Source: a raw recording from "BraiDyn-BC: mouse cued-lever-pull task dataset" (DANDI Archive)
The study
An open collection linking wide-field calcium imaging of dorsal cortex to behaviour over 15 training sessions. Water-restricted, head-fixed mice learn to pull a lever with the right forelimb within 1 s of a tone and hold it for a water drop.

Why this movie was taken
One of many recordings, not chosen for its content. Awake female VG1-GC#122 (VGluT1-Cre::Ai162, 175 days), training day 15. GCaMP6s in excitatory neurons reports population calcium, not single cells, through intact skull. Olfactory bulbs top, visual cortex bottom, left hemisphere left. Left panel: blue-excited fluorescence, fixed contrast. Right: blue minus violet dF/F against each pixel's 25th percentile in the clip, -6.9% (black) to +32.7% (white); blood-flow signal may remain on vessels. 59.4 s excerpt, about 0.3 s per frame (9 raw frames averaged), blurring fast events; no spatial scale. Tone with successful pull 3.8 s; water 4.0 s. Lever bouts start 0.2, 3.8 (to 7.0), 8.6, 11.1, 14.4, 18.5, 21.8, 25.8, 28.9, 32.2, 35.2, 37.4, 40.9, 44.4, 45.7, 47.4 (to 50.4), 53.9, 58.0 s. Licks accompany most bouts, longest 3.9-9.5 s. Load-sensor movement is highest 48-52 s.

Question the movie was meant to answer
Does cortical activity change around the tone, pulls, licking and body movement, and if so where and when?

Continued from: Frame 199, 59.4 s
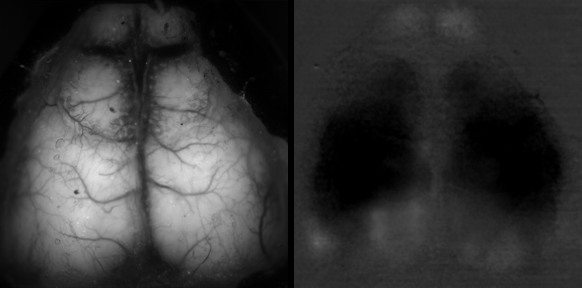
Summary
The dorsal cortex behaves as a set of bilaterally coupled excitatory networks that take turns, rather than one sheet rising and falling together. Frontal motor cortex was raised at 0.0 s and soon faded. A midline state, with retrosplenial and medial frontal cortex above sunken limb cortex, was present from 3.3 s, before the 3.8 s tone. After the cued pull, frontal-lateral and limb sensorimotor cortex rose; the limb response peaked near 5.7-6.0 s and waned during the hold and licking. Midline states recurred without a tone near 13.8, 18.0, 40.2 and 57.3 s.

Frontal and lateral somatosensory cortex, probably whisker territory, burst together at 20.7-21.0, 35.1 and 37.5 s, each time for about a second or less and after low activity. Callosal and sensorimotor connections could synchronise them. Widespread withdrawals, as at 38.4 s, probably reflect lost drive or inhibition, deepened by blood volume. Limb cortex stayed active from 48.0 to 52.2 s during strong body movement, and the movie ended in a regional withdrawal at 59.4 s, sparing visual and retrosplenial cortex.

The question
Yes for where and when; causes remain mixed. Across the 18 bouts, limb cortex is lowest just before onset, frontal cortex is highest about 0.3-0.6 s after it, and limb cortex about 0.6-0.9 s after; each exceeds nearly every time-shifted version of the bout times. Body movement gives the clearest match: limb activity follows the load sensor in 2 s bins (r = 0.90, and 0.83 without 48-52 s). Brief pulls at 40.9 and 44.4 s favour left limb cortex, fitting right-forelimb use, but other bouts are bilateral. The tone has no demonstrable effect of its own: there is one cued trial, its midline state began earlier, and pull and reward follow at once. Licking has no distinct signature, since it accompanies most bouts and cortex quiets by 8.1 s while it continues. The 0.3 s averaging, slow GCaMP6s and a sinus signal that flares at bout onset limit timing and causality.

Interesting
1. Frontal and probable whisker cortex burst together while limb cortex lags or stays low (20.7, 35.1, 37.5 s). Similar bursts occur in this mouse on days 8 and 9, often within a frame of a bout, but none met the same criterion in one clip from each of two other mice. Whisking is one explanation. Another is epileptiform activity, which in some GCaMP6 lines is large, brief and bilateral, and weak or absent in visual cortex (PMC5604087); whether this mouse has it is unknown. I am confident of the pattern, not the cause. Whisker video and field-potential recording would separate these.

2. Retrosplenial and medial frontal cortex often stand above sunken limb cortex before bouts. In this clip the consistent part is the fall of limb cortex; retrosplenial signal itself is not unusually high before bouts and peaks after onset. This could be stillness before movement rather than retrosplenial preparation; confidence is moderate. Many sessions, then silencing retrosplenial cortex, would test it.

3. The olfactory bulbs follow limb cortex about 0.6 s later (r = 0.69, against 0.49 at no delay), so they can seem to oppose it (6.6-8.1 s) or join it (12.0 s). Clips from this mouse and two others show a similar 0.3-0.6 s lag. Sniffing or breathing after movement may drive mitral and tufted cells, but delayed blood flow could contribute. Recording nasal airflow and inspecting the violet channel would test this.

